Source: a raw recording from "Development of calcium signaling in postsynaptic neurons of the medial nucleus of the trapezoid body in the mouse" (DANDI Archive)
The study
The MNTB is an auditory brainstem relay of glycinergic neurons, each driven by a giant glutamatergic synapse, the calyx of Held. Calcium was imaged in brainstem slices from mice aged one day to three weeks, spanning hearing onset at about day 12, while receptor agonists or trains of electrical stimuli were given, to ask how signalling through these receptors changes with age.

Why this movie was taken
It is one recording of many, not chosen for what it shows, and may be uneventful. The slice is from a female mouse at postnatal day 7; AMPA, an agonist of AMPA-type glutamate receptors, was applied, but its times and dose are not stored. Widefield fluorescence of GCaMP (brighter when calcium rises). Left: fluorescence, not corrected for bleaching. Right: dF/F against the first 40 s, roughly corrected for bleaching (dark grey none, black -8.6%, white +25.8%). 199 frames, about 3 s apart, 0 to 594.9 s; pixels binned 4x4; scale not recorded. Motion is not corrected: paired light and dark edges on the right suggest tissue movement, slowly darkening cells may be bleaching, and horizontal bands or uniform shifts may be optical.

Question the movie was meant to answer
Does calcium in MNTB cells change during the AMPA recording at this age, and if so when, in which cells and for how long?

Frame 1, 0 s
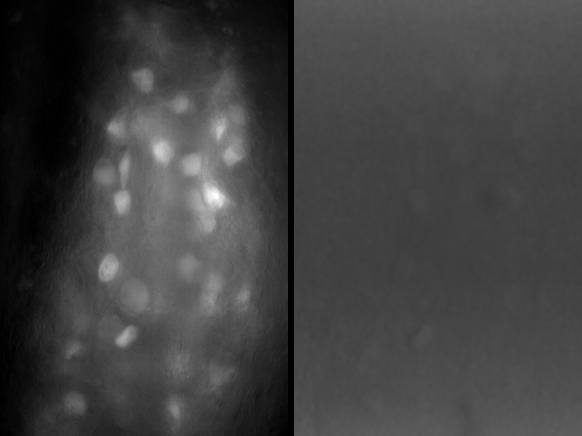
The principal neurons of the MNTB sit here at rest, about two dozen rounded or oval somata packed in a strip of neuropil, their GCaMP signal varying from cell to cell. That spread probably reflects indicator expression and depth as much as resting calcium, so it cannot be read as some cells being more active. In the intact brainstem, each neuron is driven by one calyx of Held, whose glutamate opens AMPA receptors, fires the cell, and makes it release glycine onto its targets. At P7, before hearing onset, the calyx is known to be already large but still maturing, and the drive comes from spontaneous cochlear activity, which a slice lacks.

Bath AMPA bypasses the calyx and tests the receptors on the neurons directly. Calcium could enter through AMPA receptors lacking GluA2, which are known to be common in young MNTB, or through voltage-gated channels opened by the depolarisation; pumps, exchangers and mitochondria would then clear it.

No neuron stands out in dF/F by more than a faint trace: one elongated soma is slightly lighter with a dark edge, which fits a small tissue shift better than a calcium event. The network looks quiet, though this frame is itself part of the baseline.

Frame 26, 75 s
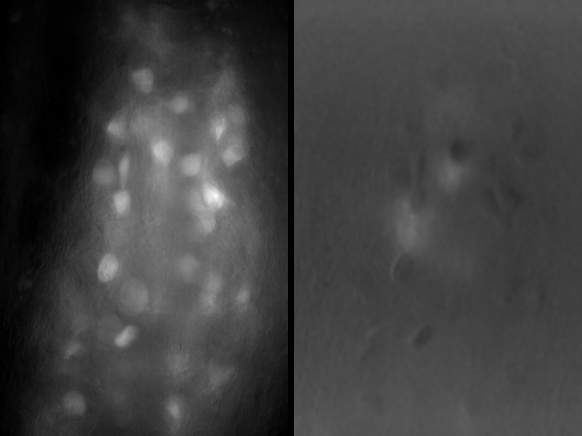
Calcium is probably beginning to rise in a few local patches of the nucleus, but not yet in the sharply focused principal neurons. From about 36 s a diffuse glow builds between two somata along one flank of the nucleus, and a second just beside the bright central soma; both strengthen steadily to 75 s without falling back, reaching only a few percent dF/F. A fainter patch appears later deeper in the strip.

Their soft outlines suggest neurons below focus, or dendrites and glia in the neuropil, which this movie cannot separate. A sustained climb over some 40 s suits agonist slowly reaching the tissue better than brief spontaneous firing, but with no application time AMPA remains a guess, and a focus change could contribute.

The sharp somata stay flat or darken, which fits bleaching and movement: the oval soma's light rim opposite a dark one marks a small sideways shift, not calcium entry.

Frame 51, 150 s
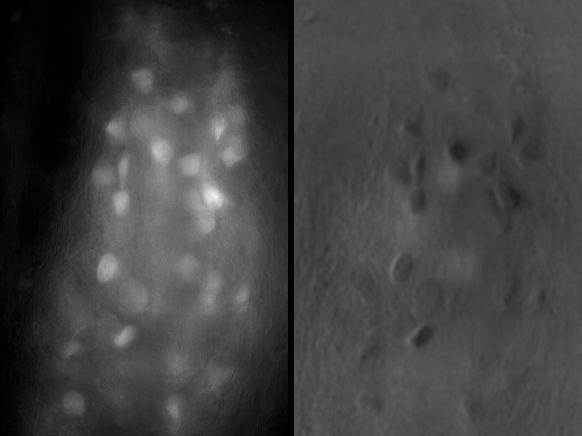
The local calcium signals are past their peak but largely persist, while the sharply focused principal neurons still show none. The patch between the two flank somata and the one beside the bright central soma reach nearly 5% dF/F at about 75 s, then lose only about a quarter by 147 s. The deeper patch brightens later, reaches about 2.5% by 114 to 126 s, and is still near that level at 147 s.

If these glows are calcium, entry and clearance must be nearly balanced in cells below focus, or in glia and dendrites of the neuropil. Staggered signals this slow could be local glial events, neurons reached by agonist at different times, or a gradual focus change. My earlier leaning toward AMPA arriving is weakened, because the focused neurons, expected to carry AMPA receptors, do not join in.

Those somata instead darken steadily, the brightest among the most, which suits indicator bleaching beyond the correction better than falling calcium; light rims on the oval and lower elongated somata show continuing tissue drift.

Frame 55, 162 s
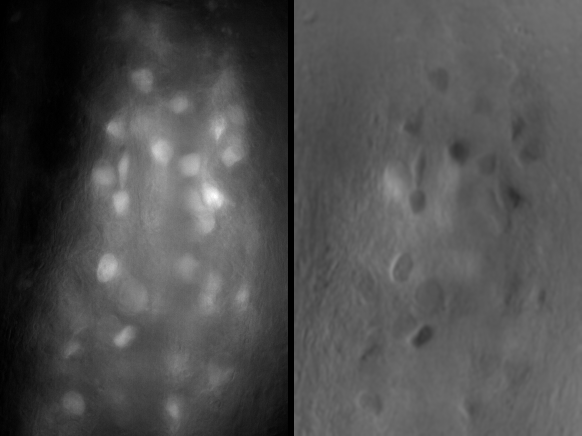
Calcium begins to rise across the nucleus within about 12 s, and one round soma on the flank, probably a principal neuron beside the elongated soma, leads. It lightens from 153 s and reaches about 8% dF/F at 162 s, in raw fluorescence too. The whole cell body fills without an equally strong dark edge opposite, so calcium entry explains it better than drift. The neuropil streak below the bright central soma follows at about 7%, the tissue beside the oval soma brightens too, and the middle of the nucleus as a whole gains about 4 points.

The sharp somata also brighten, by two to four points, though many still look dark because they had sunk below their surroundings; light from cells and neuropil above and below them may supply much of that gain. Tissue outside the nucleus gains about 1 to 4 points, so part of this shared onset is probably optical or scattered.

A start at several sites together fits AMPA reaching the nucleus better than a spontaneous event in one cell. It would depolarise the neurons and open voltage-gated channels, or enter through AMPA receptors that at this synapse are largely GluA2-lacking before hearing onset (PMC6961283).

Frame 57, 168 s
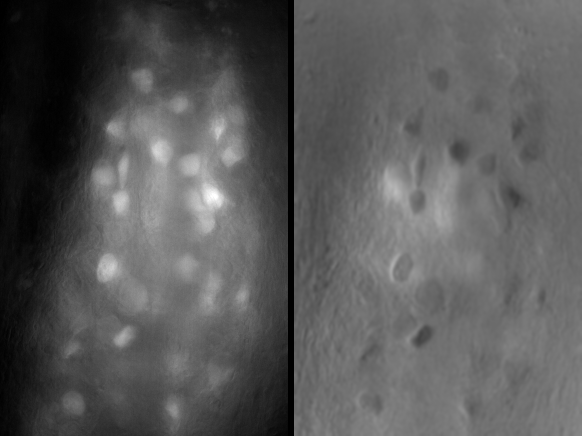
The calcium rise now separates from the field-wide brightening and is clearly centred on the nucleus. In 6 s the middle of the nucleus gains about 3 points, to nearly 8% dF/F, while tissue outside gains less than 1. Much of the earlier lift outside the nucleus could have been optical, but that cannot account for the present climb.

The round flank soma reaches about 12%, most strongly along its outer and lower side. That lopsidedness matches the light rim on the oval soma, so drift may add to the signal, but a glow filling most of the cell still favours real calcium entry. The neuropil streak rises faster, and its lower end overtakes the upper part at more than 12%. It probably reflects dendrites, glia or neurons below focus. The deeper patch lifts by several points too.

The sharp neighbouring somata brighten by 2 to 3 points each, no more than the tissue around them. Widefield light from other depths could produce that, so their own calcium is not resolved. A rise shared by the whole nucleus makes a common stimulus such as arriving AMPA much more plausible than one cell firing spontaneously.

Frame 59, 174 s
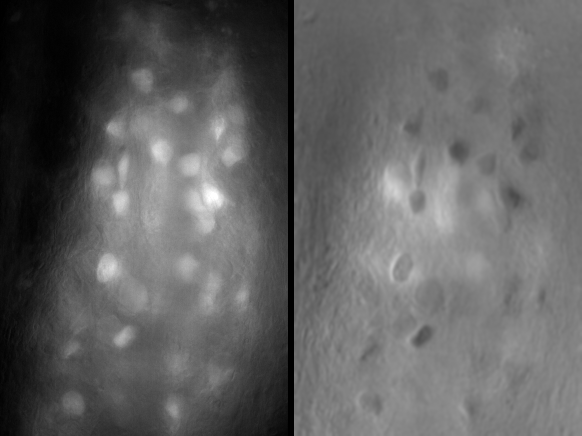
Calcium keeps rising throughout the nucleus, and at least two softly focused cells, probably principal neurons just below the focal plane, now climb ahead of it. One, beside the brightest soma, goes from level with its surroundings at 168 s to a distinct pale glow by 174 s. The other is the deeper glow, which overlies a blurred soma in the raw fluorescence, so a neuron is a better reading there than diffuse neuropil or glia. Each gains about 4 points, against nearly 3 for the middle of the nucleus.

A mottled glow also appears beyond the upper end of the cell strip, where no soma is resolved; dendrites, axons or glia could produce it. The round flank soma and the neuropil streak each add about 3 points, so entry there still exceeds clearance.

Tissue outside the nucleus now hardly changes, which leaves little room for a field-wide optical cause. Spread to separate sites within seconds supports a shared stimulus, probably arriving AMPA. The sharpest somata also brighten, but no faster than the tissue around them, so their own share stays hidden beneath light from other depths.

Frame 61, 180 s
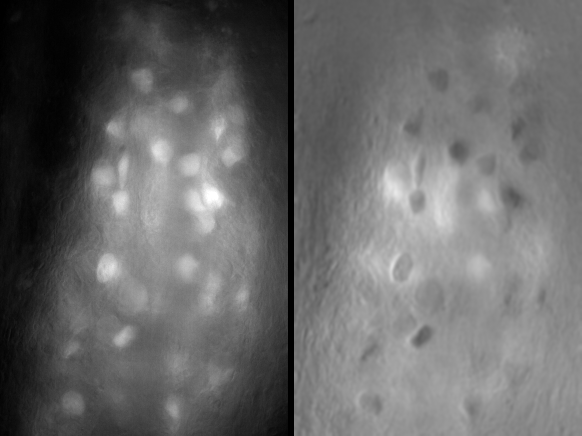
Calcium is still rising across the nucleus, with the later-recruited cells gaining fastest. The softly focused soma beside the brightest cell and the deeper one each add about 4 points and stand out as discrete, cell-sized glows, which strengthens the reading of neurons just below focus. The round flank soma and the neuropil streak also climb, by about 3 points to 17 to 19% dF/F, but now only about as fast as the tissue around them. Their lead has stopped widening, perhaps because entry there is coming into balance with clearance, though slow GCaMP kinetics may smooth the curve.

The neuropil outside the oval soma and lower in the nucleus gains almost 3 points as well, where dendrites, glia or out-of-focus cells could contribute. Tissue beyond the nucleus barely changes, so this broad gain is probably mostly calcium and scattered light from within the nucleus, not a shift of the whole image.

Sustained, staggered rises fit an agonist penetrating the slice better than brief spontaneous firing, but AMPA's arrival remains inferred. The sharpest somata look dark beside their neighbours yet are brighter than a few seconds ago.

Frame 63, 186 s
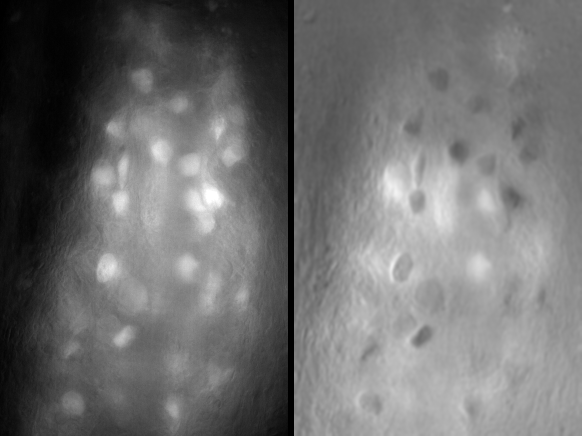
The calcium rise is slowing over much of the nucleus, and the softly focused deeper neuron is the clearest site of continuing gain. It adds about 3.5 points, filling a compact, cell-sized area, while the soma beside the brightest cell adds less. The middle of the nucleus gains under 2 points, against more than 2.5 in the previous 6 s. The round flank soma and the neuropil streak still climb by about 2 points, to around 20% dF/F, without any sign of decline. Cells that responded first are thus slowing while a later one still rises steeply. That order would fit agonist reaching neurons at different times, though differences in receptor number, calcium buffering or clearance could also stagger the responses.

A tiny spot well beyond the upper end of the nucleus appears at 183 s and persists; a glial process or drifting material could produce it.

The neuropil around the oval soma and lower in the nucleus lightens too, but too broadly to separate calcium in fine processes from scattered light. The sharpest somata rise only with the tissue around them, so their own response is unresolved; AMPA remains the probable but unproven cause.

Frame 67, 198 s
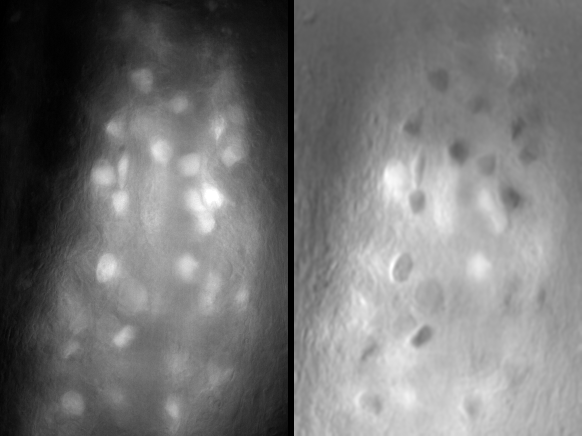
Calcium in the nucleus as a whole is nearing its plateau while a second group of cells rises steeply. The soma touching the lower side of the brightest cell climbs at each step, from about 14 to 19% dF/F, and also brightens in raw fluorescence, so real calcium entry probably outweighs drift. It is fairly well focused, which weakens the idea that only blurred cells respond. Farther down the nucleus, a blurred soma climbs to a clear pale glow of about 23%, and a neuropil patch beyond and below the oval soma strengthens too.

The first softly focused neuron beside the brightest cell levels off at about 19% and loses ground to its surroundings just as its neighbour rises, suggesting that clearance is catching up with entry there, perhaps helped by receptor desensitisation. The deeper neuron is also levelling, whereas the round flank soma still gains about 3 points.

The lower sites reach half of their rise about 12 to 15 s after the streak and the round soma. That order down the strip fits agonist spreading through the slice, though unequal sensitivity could also produce it. Most sharp somata, including the brightest, have brightened only as much as the tissue around them, so they cannot be counted as responders or as silent.

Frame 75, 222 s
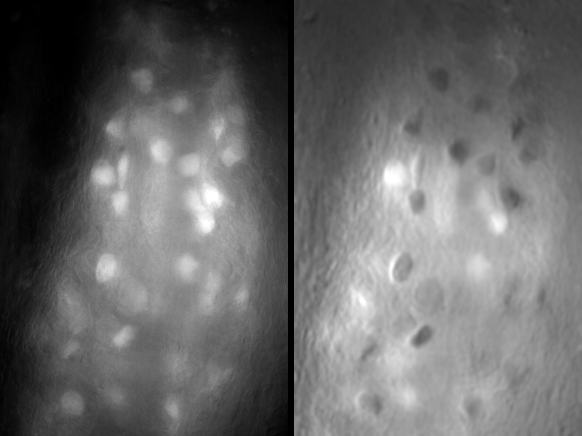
The calcium signal peaks across the nucleus at about 201 s, at roughly 16% dF/F in its middle, and then concentrates in a few late, strong responders. The well-focused soma touching the lower side of the brightest cell climbs steeply to about 24% at 213 s. The round flank soma peaks near 25% at the same time, and drift is unlikely to explain signal filling the cell body. A blurred soma lower in the nucleus reaches a similar level, and a compact spot in the flank neuropil below the oval soma climbs to about 25%; it could be a small cell or a process.

Meanwhile the deeper neuron, the neuropil streak and the first softly focused neuron begin to fade, by about 2 points, probably as pumps and exchangers overtake entry. If AMPA is still present, desensitisation could contribute, and unequal receptor number or calcium buffering could explain why neighbours differ.

The abrupt dimming at 222 s falls mainly on the margins of the field and tissue outside the nucleus, so it is probably optical rather than calcium recovery. The sharp somata crest and start to fall with the surrounding tissue, which again leaves their own responses unresolved, and AMPA as the cause unproven.

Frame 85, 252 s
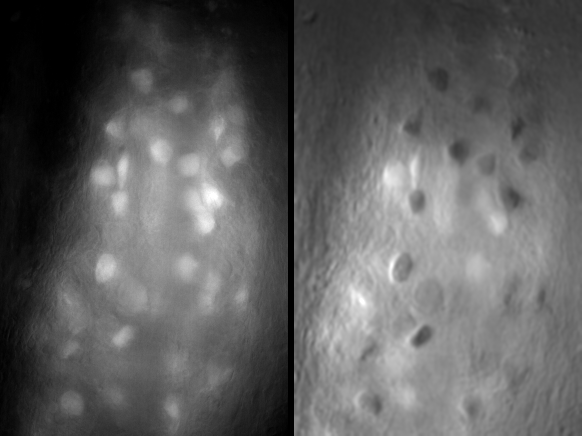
Most responders are now clearing their calcium, but one more cell is still gaining. The middle of the nucleus falls from 15 to about 12% dF/F, the round flank soma from about 24 to 19%, and the well-focused soma below the brightest cell from about 23 to 18%. The deeper neuron and the neuropil streak remain well above baseline at about 16%. Falling this gradually, over tens of seconds, suggests extrusion and mitochondrial uptake slowly outpacing a waning entry, through either AMPA receptor desensitisation or agonist washout, which cannot be told apart here.

The exception is the narrow elongated soma beside the round one. It holds at 16% while everything around it falls, and its brightness above its surroundings grows by more than a quarter, in raw fluorescence too and after allowing for tissue drift. It is therefore probably a late responder. The compact flank spot also stays high.

The dimming at 222 s reversed by 228 s and returned at 249 s, strongest at the margins and outside the nucleus, supporting an optical cause. The other sharp somata sink with the tissue around them, so whether they took part cannot be resolved.

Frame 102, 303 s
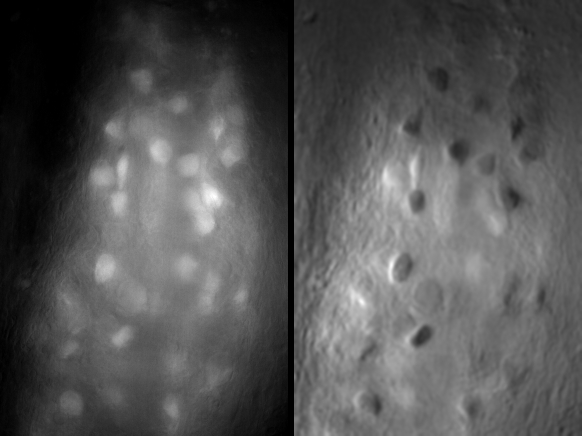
The responding neurons continue to clear their calcium slowly, without recruiting others. The round flank soma fades from about 19 to 15% dF/F, the well-focused soma below the brightest cell from 18 to 13%, and the deeper neuron from 16 to 12%; the middle of the nucleus falls to about 9%. Recovery on this scale is much slower than GCaMP's own decay, so some calcium entry probably persists, through lingering agonist or incompletely desensitised receptors, while pumps, exchangers and mitochondria gradually win. Slow clearance alone could also produce this tail.

The narrow elongated soma stops gaining, but keeps its extra brightness over its surroundings while both decline together. A late rise followed by a sustained high level suits a late responder better than drift. The light outer side of the round soma resembles the persistent rim on the oval soma, so that edge is probably tissue drift, although the cell interior remains raised too. The compact flank spot outlasts the others but also begins to soften.

The extra darkening at 303 s affects the margins and tissue outside the nucleus and nearly spares its middle, so it is probably optical. The sharp somata keep sinking with their surroundings.

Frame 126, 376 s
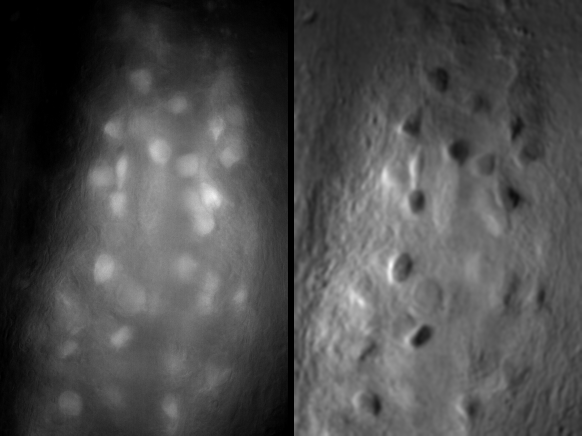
The nucleus continues its slow calcium recovery, with no new cell recruited, but it is far from finished. The middle of the nucleus passes half of its peak signal at about 330 s and still holds nearly 7% dF/F at 376 s. The round flank soma declines from about 15 to 12%, the well-focused soma below the brightest cell from 13 to 8%, and the deeper neuron from 12 to 8%. The narrow elongated soma and the compact flank spot decline as well. So slow a tail suggests extrusion working against a small remaining entry or store release, but the movie cannot tell which.

The neuropil streak loses about 3 points over the same interval, as the nucleus around it does, so much of its signal behaves like recovering calcium. Its edge becomes clearer only because the surrounding glow fades, or because a slight position change reveals an elongated structure there. Somata shift a little toward the flank, so the rims on the oval and round cells are probably mostly drift.

The margins lighten around 327 s and darken at 376 s, outside the nucleus too, which is probably optical. Most sharp somata now lie near or below their starting level, as bleaching would leave them.

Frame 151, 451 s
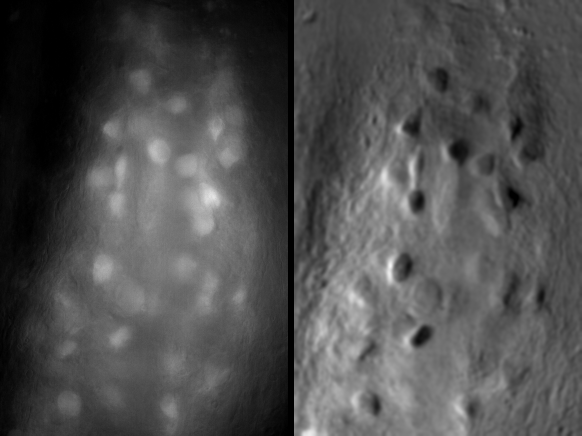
The nucleus is still settling toward rest, and no principal neuron visibly starts a new calcium rise. About a third of the peak signal remains in its middle at 451 s, roughly 5% dF/F. The round flank soma still holds about 9%, and the deeper neuron and the well-focused soma below the brightest cell about 5%, although they now differ little from their surroundings. Extrusion is probably outpacing a small residual entry, whether agonist washed out or receptors desensitised.

The narrow elongated soma falls too, yet stays brighter above its surroundings than before the response, which supports a late calcium rise that is clearing slowly. The light side against a darker one comes from the somata shifting slightly further toward the flank. The neuropil streak falls by about 2 points, as the nucleus does, so its persistent outline does not mean that its signal is fixed.

A bright patch grows at the lower flank edge of the field from about 405 s and shifts toward that edge faster than the tissue drifts. Moving material, or a signal spreading along a process, therefore fits better than one stationary soma responding late. Most sharp somata are now dimmer than at the start.

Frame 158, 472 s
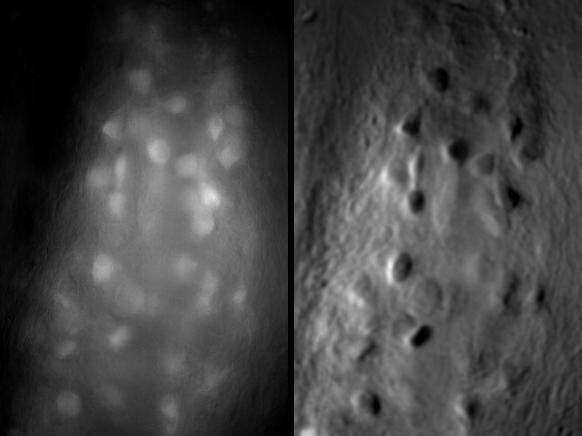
The nucleus keeps drifting back toward rest over these 21 s, and no principal neuron visibly starts a calcium rise. The middle of the nucleus, the round flank soma and the deeper neuron each lose half a point to a point, so the slow decline continues; extrusion or further bleaching could produce a change this small. The round soma keeps its light outer side and the deeper neuron is barely distinguishable from the neuropil.

The well-focused soma below the brightest cell keeps its pale, narrow band, but its signal falls with the nucleus, from about 5 to 4% dF/F. Its fixed outline fits a shifted cell border, while the declining level could still include a little leftover calcium. The patch at the lower flank edge brightens further at the border itself and then slows, in keeping with something that has moved there rather than a brief calcium transient.

The darkening at 472 s appears within one frame, is strongest in tissue outside the nucleus and at the margins, and nearly spares the middle of the nucleus, so it is probably optical rather than a shared fall in calcium.

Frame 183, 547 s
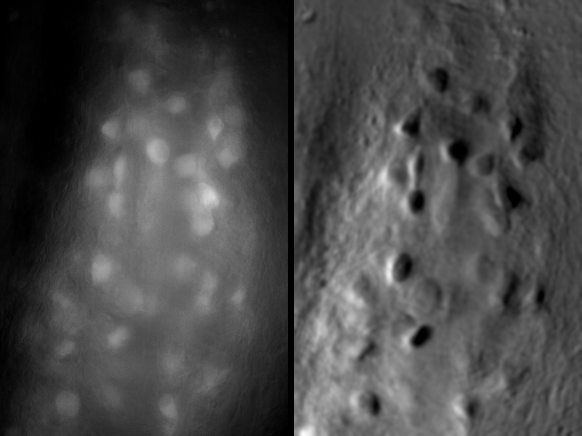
The nucleus fades further toward rest over another 75 s, and no neuron visibly starts a calcium rise. Its middle falls from about 4.5 to 3% dF/F, passing a quarter of the peak signal at roughly 490 s. The deeper neuron drops from 4 to 2% and now sits marginally darker than the neuropil on one side, so its calcium has probably returned close to baseline, with bleaching and drift now weighing heavily on its signal. The round flank soma likewise falls from about 8 to 7%, with a dim interior and a light outer side.

The pale band at the well-focused soma below the brightest cell keeps its shape while losing about 2 points, and the neuropil streak does the same. Their outlines probably come from displaced structure, whereas the falling level could be slow extrusion, bleaching or both. The lower flank patch stays bright without a clear transient.

The missing second wave suggests that the stimulus has ended or that receptors remain desensitised, which this recording cannot separate. A darkening at 535 s, mainly outside the nucleus, is gone in the next frame, so it is probably optical rather than a shared calcium change.

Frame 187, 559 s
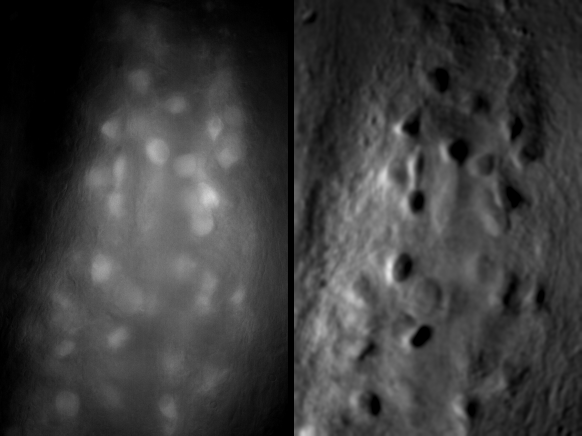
The nucleus remains near rest, with no neuron starting a calcium rise over these 12 s. The dF/F signal dims at 553 s, chiefly outside the nucleus and at the margins, recovers by 556 s and dims again at 559 s, this time by about a point in the middle of the nucleus too. Tissue outside follows the same course more strongly, and the contrast between somata and neuropil is nearly preserved. An optical change is therefore more likely than a shared fall in calcium, which should be strongest in the neurons that had responded and would not be expected to reverse and repeat within seconds.

The deeper neuron stays close to the neuropil level, and the round flank soma keeps its dim interior, so neither shows renewed entry. The pale band at the well-focused soma below the brightest cell and the neuropil streak also keep their shapes, as displaced structure would. Small residual elevations could still be hidden by bleaching, so complete recovery cannot be proven.

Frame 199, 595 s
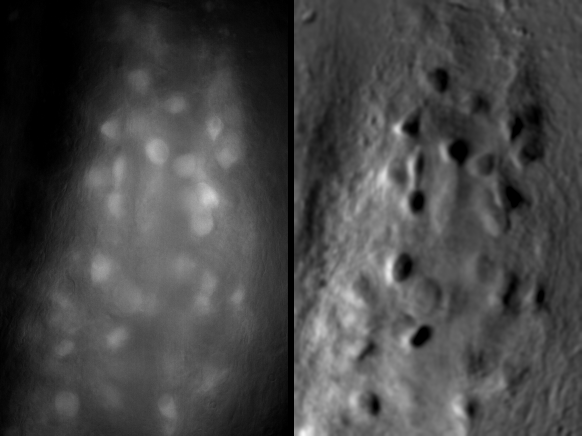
The nucleus ends the recording close to rest: over the last 36 s no neuron visibly starts a calcium rise, and the former responders hold their levels. The middle of the nucleus sits about 2% above baseline and the round flank soma about 6%, while the neuropil streak and the pale band below the brightest cell keep their shapes, as displaced structure would. A small area at the upper end of the opposite flank darkens by about 2 points from roughly 582 s, while tissue beyond the nucleus does not. A local focus change or passing material could do this; a fall in calcium there cannot be excluded.

Taken together, the movie supports a calcium rise across the whole nucleus from about 150 s, peaking near 201 s and half cleared by about 330 s, with a slow tail to the end. Within it, a minority of cells rise clearly above their surroundings at staggered times. Whether the dark, sharp somata took part is unresolved, because they brightened about as much as the tissue around them. AMPA is the probable cause, but unrecorded timing leaves this unproven. The earlier patches from 36 s remain unexplained.

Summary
MNTB principal neurons are normally driven by the calyx of Held, whose glutamate opens AMPA receptors. Bath AMPA acts on those receptors directly. Calcium can then enter through receptors lacking GluA2, which dominate at this synapse before hearing onset (PMC6961283), or through voltage-gated channels; pumps, exchangers and mitochondria clear it.

The nucleus began quiet. From about 36 s, weak patches of calcium signal, up to 5% dF/F, rose beside the focused somata and only partly faded by 150 s. From about 150 s the whole nucleus brightened, reaching about 16% in its middle at 201 s, while tissue outside gained only about 3 to 5 points. The round flank soma led, with the neuropil streak close behind. Two softly focused neurons then pulled ahead of their surroundings, followed by the soma touching the brightest cell, a blurred soma lower down and a flank spot. The strongest reached about 25% at 213 s or later. The narrow elongated soma came last, standing out most at about 250 to 300 s.

The signal in the nucleus halved by about 330 s. Roughly a third remained at 451 s and an eighth at 595 s, with no second wave. Tissue drifted slowly toward the flank, which explains the late rims.

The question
Yes: calcium rises across the nucleus and, above that shared rise, in a minority of identifiable cells. The frame at 168 s shows the rise centred on the nucleus, 201 s its peak and 222 s the strongest cells; 451 s shows incomplete recovery. Responses last minutes, with half-recovery about two minutes or more after each peak.

Most sharply focused somata look dark but brightened by about 5 to 14 points, no more than the tissue around them. Light from other depths could supply all of that, so the movie cannot tell whether they responded.

AMPA is the probable cause, but its timing is unrecorded. Other AMPA recordings examined also change near 145 to 150 s, which supports a shared application time. A P8 slice rose by about 16 points, with much drift and brightening outside the nucleus; two P7 slices changed by only a few points, one more strongly outside the nucleus. Part of the onset may therefore be optical, and P7 slices differ. Bleaching and drift leave complete recovery unproven.

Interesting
1. The brightest, sharpest somata rise no more than the haze around them, whereas several clear responders start dim or blurred. Bright cells could be damaged, calcium-loaded or overfilled with indicator, or simply hidden under out-of-focus light. Confidence in the pattern is fairly high; in any cause, low. Optical sectioning during AMPA, then high potassium and ionophore with a viability dye, would show whether they can respond.

2. Neighbouring neurons differ in timing: the softly focused cell beside the brightest one levels off as the soma touching its lower side climbs, and the elongated soma gains as the round one fades. Uneven agonist access, receptor number or calcium buffering could explain this. Confidence in the stagger is high. Repeated applications with a tracer dye would show whether the order is fixed; a blocker of GluA2-lacking receptors would test the entry route.

3. Slow patches appear from 36 s, before the main response, and persist until it covers them. They could be glial calcium events, early-exposed dendrites or focus changes. Confidence is low. Glial labelling, a no-agonist control and focus-stabilised optical sectioning would separate these.

